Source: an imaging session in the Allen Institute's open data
# A quiet neuron that won 77 rewards in mouse motor cortex

For eighteen minutes, a thirsty mouse's water depended on a single neuron in its motor cortex. Whenever that cell glowed above a threshold, a spout slid toward the mouse's mouth. The spout arrived in time on 78 of 87 trials, and the mouse collected 77 rewards. By the usual score, the animal had mastered a brain-computer interface.

Yet the neuron never produced a detectable burst. Its threshold lay below its resting glow, so that glow and the random flicker of dim light were enough to move the spout. The session was in effect a control experiment, showing a patch of cortex when reward comes without any need to fire. A few nearby cells did fire, in large and rare bursts. One favoured the seconds after water arrived, a second leaned the same way, and a third leaned toward the wait before it. The cell that supposedly earned the water took no visible part.

## The circuit and the task

The cells lay 150 micrometres deep in primary motor cortex, in upper layer 2/3. Excitatory neurons in this layer combine input from sensory cortex, thalamus and one another, and pass the result to the deeper neurons that address the brainstem and spinal cord. Their activity reorganises as animals learn movements. Tying reward to one of them, the conditioned neuron, asks whether the brain can find the one cell that matters and drive it harder.

Usually it can. In the published version of this task, mice raised the conditioned neuron's activity about 2.2-fold within 40 trials while most surrounding cells changed little. Brief bursts moved the spout, mostly in the last second before reward (Daie et al., 2026, bioRxiv preprint).

The mouse here was an eleven-month-old female whose excitatory neurons made the calcium indicator GCaMP8s, which brightens when a cell fires. The indicator was tethered to ribosomes. Other work shows that this confines it to cell bodies and removes most of the signal from surrounding fibres, at a cost in brightness (Grødem et al., 2023, Nature Communications). Eighteen hand-picked cells in a field about a millimetre wide were followed at 58 frames per second, through under two minutes of rest and then the task. One was the conditioned neuron. The other seventeen are called neighbours here, although their distances from it are unknown.

Each trial began with a tone. The spout then had ten seconds to travel 7 millimetres, at a speed set by how far the conditioned neuron's brightness exceeded the threshold. A lick after it arrived released water. A three-second pause followed, and the next trial then waited until the neuron's signal had stayed low for a fifth of a second. The voltage driving the spout followed that neuron's frame-by-frame flicker and no other cell's, which confirms both the link and the timing. All numbers below come from this one session unless another source is named.

## The conditioned neuron moved the spout without bursting

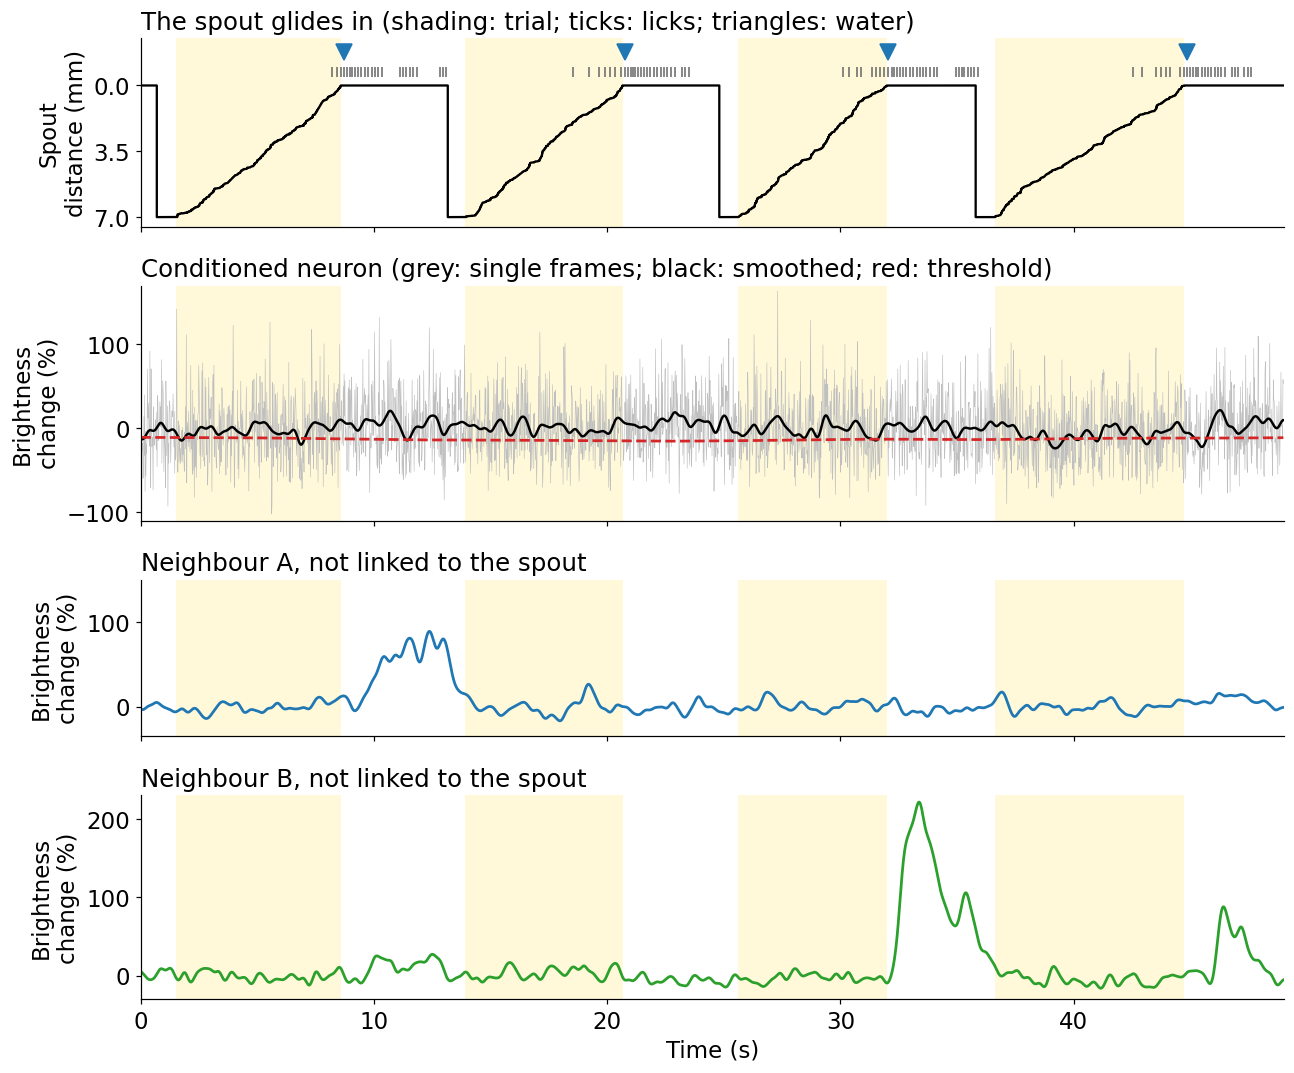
In the four trials above, the spout advances at an almost constant speed while the conditioned neuron hovers around one level. Two neighbours, called A and B, show what real bursts look like in the same field at the same time, and these are among their largest. The conditioned neuron had no such event during rest or the task. A brief rise of about 35% above its baseline would have been detected, and the neighbours' bursts reached 222%. Single spikes and small clusters could have gone unseen, so the cell is best called quiet, not silent.

Its light was very noisy. Successive frames scattered by about 36% of its mean brightness, and 93% of its variance was flicker that did not carry over from one frame to the next. Calcium cannot do that, because its signal outlasts many frames. Counting a small number of photons can.

The threshold sat 12% below the cell's average brightness, and 61% of frames exceeded it. Bright frames pushed the spout forward, but dim ones never pulled it back. The interface was therefore a ratchet that turned noise into steady progress. The spout took a median of 6.6 seconds to arrive and covered 15% of its path in the final second, just what constant speed predicts.

The order of the cell's fluctuations did not matter. Replayed through the task's rule, its real signal gives 80 arrivals, close to the actual 78. With its frames scrambled within half-minute stretches, which destroys any burst or response to the tone, it gives about 84, at the same median time. With the flicker smoothed away, it gives only 37. Noise supplied about 45% of the drive, and the resting glow above threshold supplied most of the rest.

## Its slow drift set success and failure

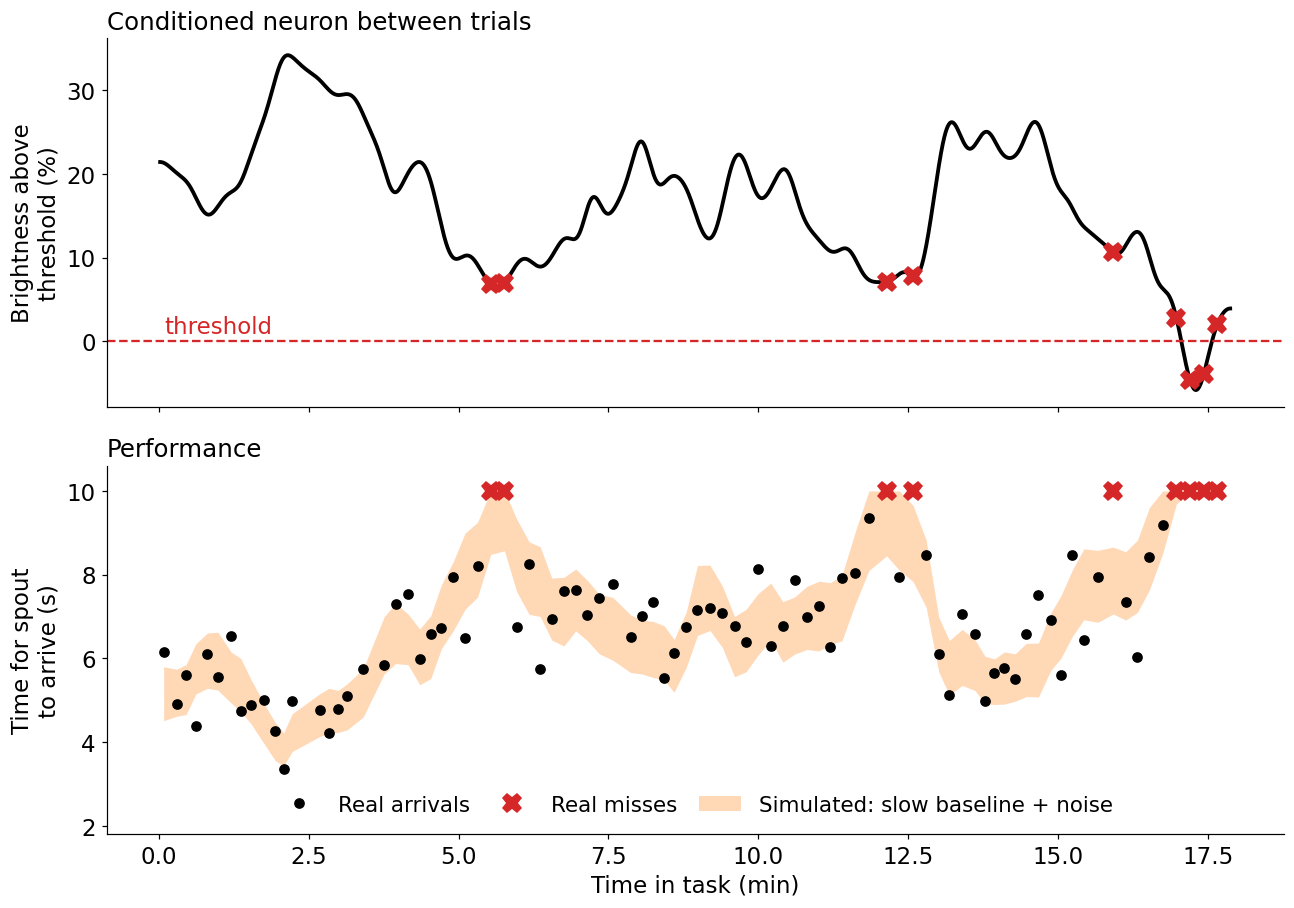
Performance rose and fell in a way that invites a story about the mouse. The spout's travel time dropped unevenly from 6.2 seconds on the first trial to 3.4 on the twelfth, the fastest of the session, like rapid learning. The session ended with four misses in a row, like fatigue. Overall the first twenty trials all succeeded and lasted a median of 5.0 seconds. Only 15 of the last twenty did, and their median, misses included, was 7.4.

All of this followed the conditioned neuron's brightness between trials, when it could not move the spout. That level climbed to 34% above threshold in the third minute, sagged twice, and sank to 6% below threshold near the end. Brightness in the pause before a trial predicted the trial's length, with a rank correlation of −0.62. All nine misses followed one of the 23 dimmest pauses, and one of them also coincided with a two-second stall in imaging. A simulated cell with only the slow baseline and random noise reproduced the travel times with a correlation of 0.88, or 0.84 with the baseline taken from the pauses alone. The simulation includes a 12% cut in the interface's gain made around trial 13, which explains a small part of the slowing.

The neuron showed no sign of being recruited. It was slightly dimmer during trials than between them, and its signal in the last second of each trial, relative to its baseline, did not grow over the session.

The cause of the drift is less certain. A slow change in steady firing would be a legitimate way to work the interface, and cannot be excluded. But the cell's second-to-second fluctuations barely grew when it was brighter, although more spikes should enlarge them. Eight other cells wandered about as much or more, and between the first and last two minutes individual cells changed by anything from −57% to +26%. Meanwhile the tissue slid about 5 micrometres sideways. Cell bodies slipping relative to their outlines and the focal plane are the likelier explanation.

## A few neighbours produced most of the activity

The conditioned neuron's quietness was ordinary in this sample. The eighteen cells produced 81 detectable transients during the task, about one per cell every four minutes. Eight cells had none. Four cells produced 64 of them, or 79%, and even the busiest managed only 1.2 per minute. The average cell spent less than 1% of its time in a detectable event.

The median transient was a 47% rise, not far above the detection limit of 27 to 50%, so many smaller ones were probably missed. Only one downward excursion met the same criterion, which makes noise an unlikely source, although up to a fifth of the transients fell below the limit once brain motion was allowed for. Thirty transients in five cells stood far clear of it, and these are called large bursts here. They were private to single cells: while one cell burst, the typical other cell changed by a few percent.

Sparse, unevenly shared firing is well known in layer 2/3. It is usually attributed to strong local inhibition, which holds most pyramidal cells below threshold until enough excitatory input coincides. The rates here describe only the largest events in a small, hand-picked sample, and are presumably far below true spike rates.

## Two cells burst after water, but seldom

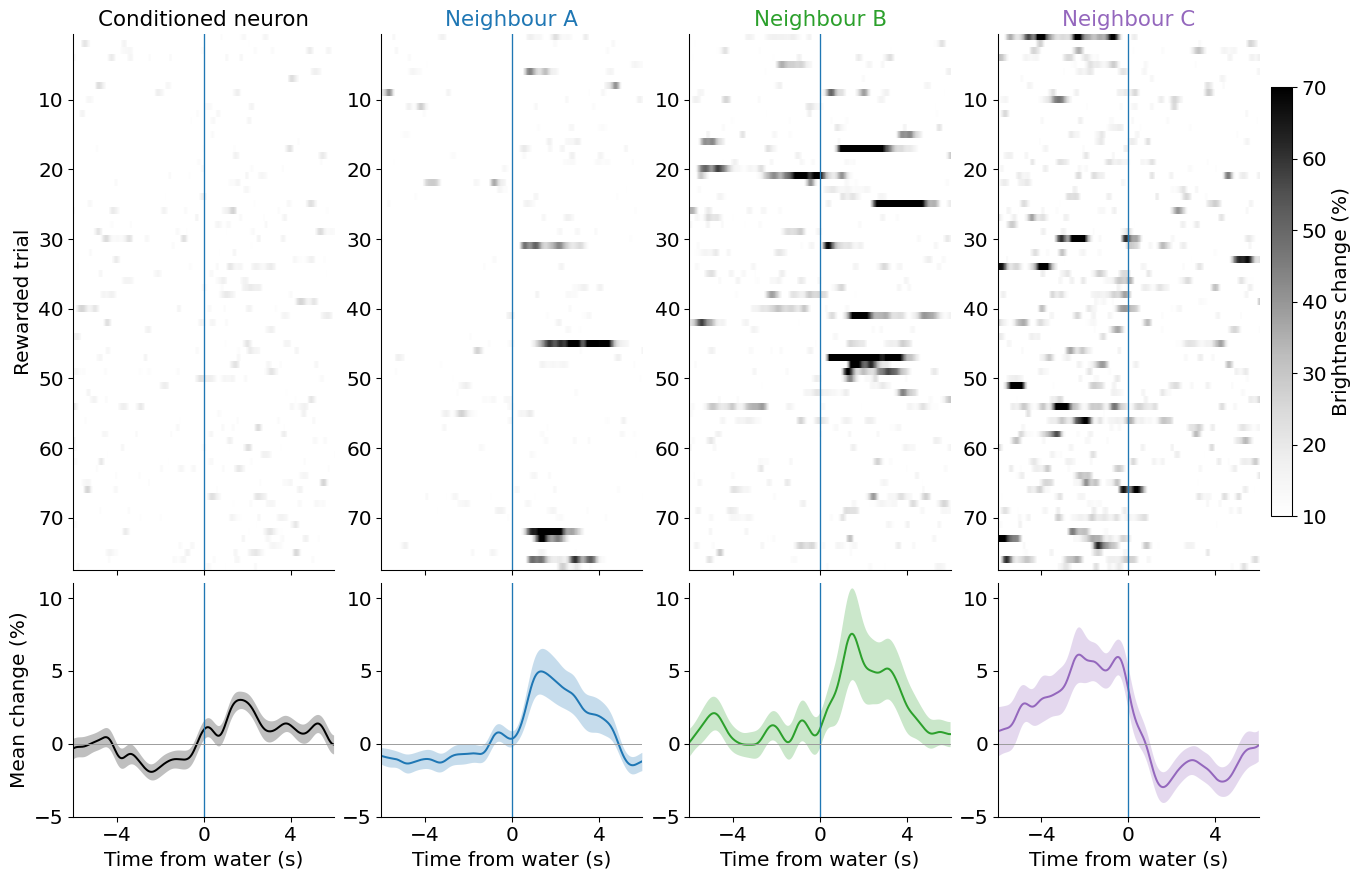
Neighbour A was precise about when it burst and very unreliable about whether it did. All six of its large bursts began between 0.4 and 1.1 seconds after water. They rose by 44 to 89% and stayed above half their peak for a median of 1.9 seconds. The four seconds after water made up only 29% of the session, and sliding the bursts in time matched this concentration less than once in a thousand tries. Yet they followed just 6 of 77 rewards. The smooth 5% average response in the figure describes almost no actual trial, since those six trials supply about three quarters of it. The cell's seven smaller transients showed no such preference, and the line between large and small was drawn after seeing the data.

Neighbour B leaned the same way less strictly. Seven of its ten large bursts peaked within four seconds of water (p = 0.03, only suggestive for one cell picked from eighteen), and its average response was too erratic to be significant. Its activity came in runs. It rose by 222%, 88%, 70% and 43% after four consecutive rewards, and produced no large burst during the last 28 rewards.

The amount of licking does not explain which rewards were chosen. The mouse made about 19 licks in the three seconds after water on either cell's burst trials, and about 20 on the others. Nor did the two cells act as a team, for both produced a large burst after the same reward only once.

Pyramidal cells in mouse motor cortex are known to respond to water, and those responses habituate with experience (Lee et al., 2022, eLife). One guess is that drinking brings A and B close to threshold every time, and that a further input occasionally tips one of them into seconds of firing. Another is that each follows an occasional movement made while drinking, such as a shift of the forepaw. No record of body movement was available to decide.

## Another leaned toward the wait

Neighbour C had the opposite preference. Eighteen of its 21 transients came while the spout was approaching, a period that filled 56% of the session (p = 0.006), and only one came in the four seconds after water. After allowing for brain motion the count was 14 of 17 (p = 0.035). Its large bursts were brief, about 0.8 seconds at half height, roughly half the length of those in A and B. A fourth cell placed nine of its ten transients in the approach, but too few survived allowing for motion to establish a preference.

C was 9% brighter during the licks that preceded water than during the licks that consumed it, and about 6% brighter after allowing for motion. Water need not be what dimmed it, however. The cell peaked at the mouse's first lick and faded over the next two seconds, on much the same course whether water followed that lick by 0.7 seconds or by 2. C was also more active at rest, with 5.8 transients per minute against 1.2 in the task, although the rest period was short and the cell was somewhat brighter then.

No cell brightened reliably in the second after the tone, and C's bursts were scattered through the wait. That fits a cell tied to fidgeting or posture, which would stop when the mouse settles to drink, better than one that signals the cue. This reading is a guess, and the evidence is weaker than for A. C was the most motion-sensitive cell of all, changing by 10% for a 2-micrometre shift, and its ten large bursts alone are too few to establish its preference.

## Licking moved the brain and imitated tuning

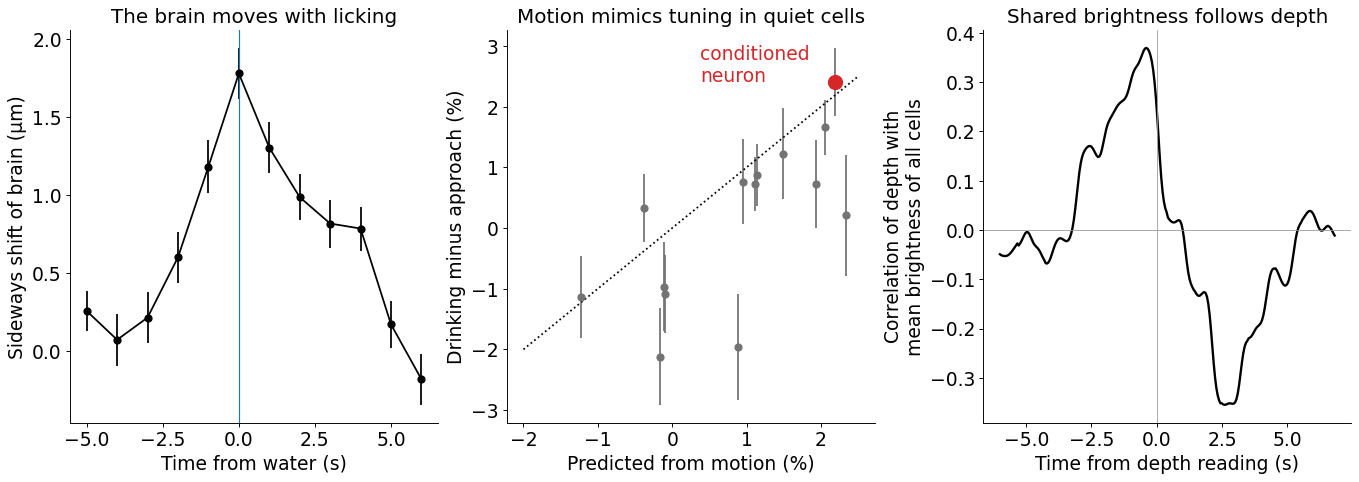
The mouse behaved like an animal that knew the apparatus. It was licking before the spout arrived on 76 of 78 arrivals, including the first, and drank at 7.7 licks per second. Its first contact came a median of 1.4 seconds early, with 1.4 millimetres still to go. That distance was the same on fast and slow trials, though it may simply mark the reach of the tongue.

As licking built up, the image of the brain shifted sideways by about 1.8 micrometres, returning over the five seconds after water. The microscope followed such shifts by repositioning each cell's outline about once a second, and did so imperfectly. A single 2-micrometre adjustment changed the conditioned neuron's measured brightness by about 5%.

This was enough to give a quiet cell a convincing reward response. The conditioned neuron was 2.4% brighter during drinking than during the approach, a difference that passed a shuffle test (p < 0.001). Its sensitivity to those adjustments predicted 2.2%, and allowing for motion left 0.2 ± 0.5%. Across the fourteen quieter cells, motion predicted the apparent preference for drinking or waiting with a correlation of 0.70. It could also account for up to half of A's average preference and most of C's.

The large bursts survived, numbering 29 after allowing for motion against 30 before. In this tissue, rare large events are better evidence of firing than small, highly repeatable averages.

One small response resisted the correction. A cell brightened by 5.6% as the spout arrived, and by about 4% with motion allowed for. However, the same cell lost more than half its brightness during the session, and its response grew as it faded, from 1.4% in the first half to 9.7% in the second. A cell sliding out of focus could behave that way.

## Much of the apparent synchrony is suspect

From second to second the cells brightened and dimmed together. The average pair had a correlation of 0.19, and 84% of pairs were positive. That could suggest a shared drive such as arousal, but the common signal was indifferent to the task, differing by only 0.3 ± 0.5% between waiting and drinking.

It did follow the microscope's estimate of depth, as the right panel above shows. Shared brightness correlated with each depth reading at +0.37 just before it and at −0.35 about 2.6 seconds later. Such a reversal is what an automatic focus correction would produce if it overshot, although that mechanism is an inference. Motion readings predicted a third of the shared variance in held-out stretches of the session, and allowing for them lowered the average correlation to 0.15.

Those readings were coarse, so the remainder could be further motion, stray light from surrounding tissue, real common input, or blood flow, which is known to alter even activity-independent fluorescence in layer 2/3 (Yogesh et al., 2025, eLife). These correlations cannot be taken as evidence that the cells are connected.

## What the session says about learning

Reward can single out a neuron only if outcomes depend on what that neuron does. Here a burst would have sped the spout, but none was needed, and the spout's speed mostly reported noise and drift. Nine trials in ten succeeded regardless. In theories of reward-guided plasticity, synapses change when recent activity coincides with an outcome better than expected. This circuit had little of either ingredient: no detectable bursts in the target cell, and water that was nearly certain.

That is a plausible reason why no learning appeared, but one short session cannot prove it. The cell might have been unhealthy or poorly in focus, and the mouse's training history is unknown. What the session does show is that a 90% success rate, an apparent early improvement and a statistically solid reward response can all arise without a visible burst from the conditioned neuron. The clearest neural activity lay in a handful of its neighbours, which burst on only a small fraction of trials. One clearly saved its largest bursts for the seconds after water, and two others showed weaker leanings toward one phase of the trial.

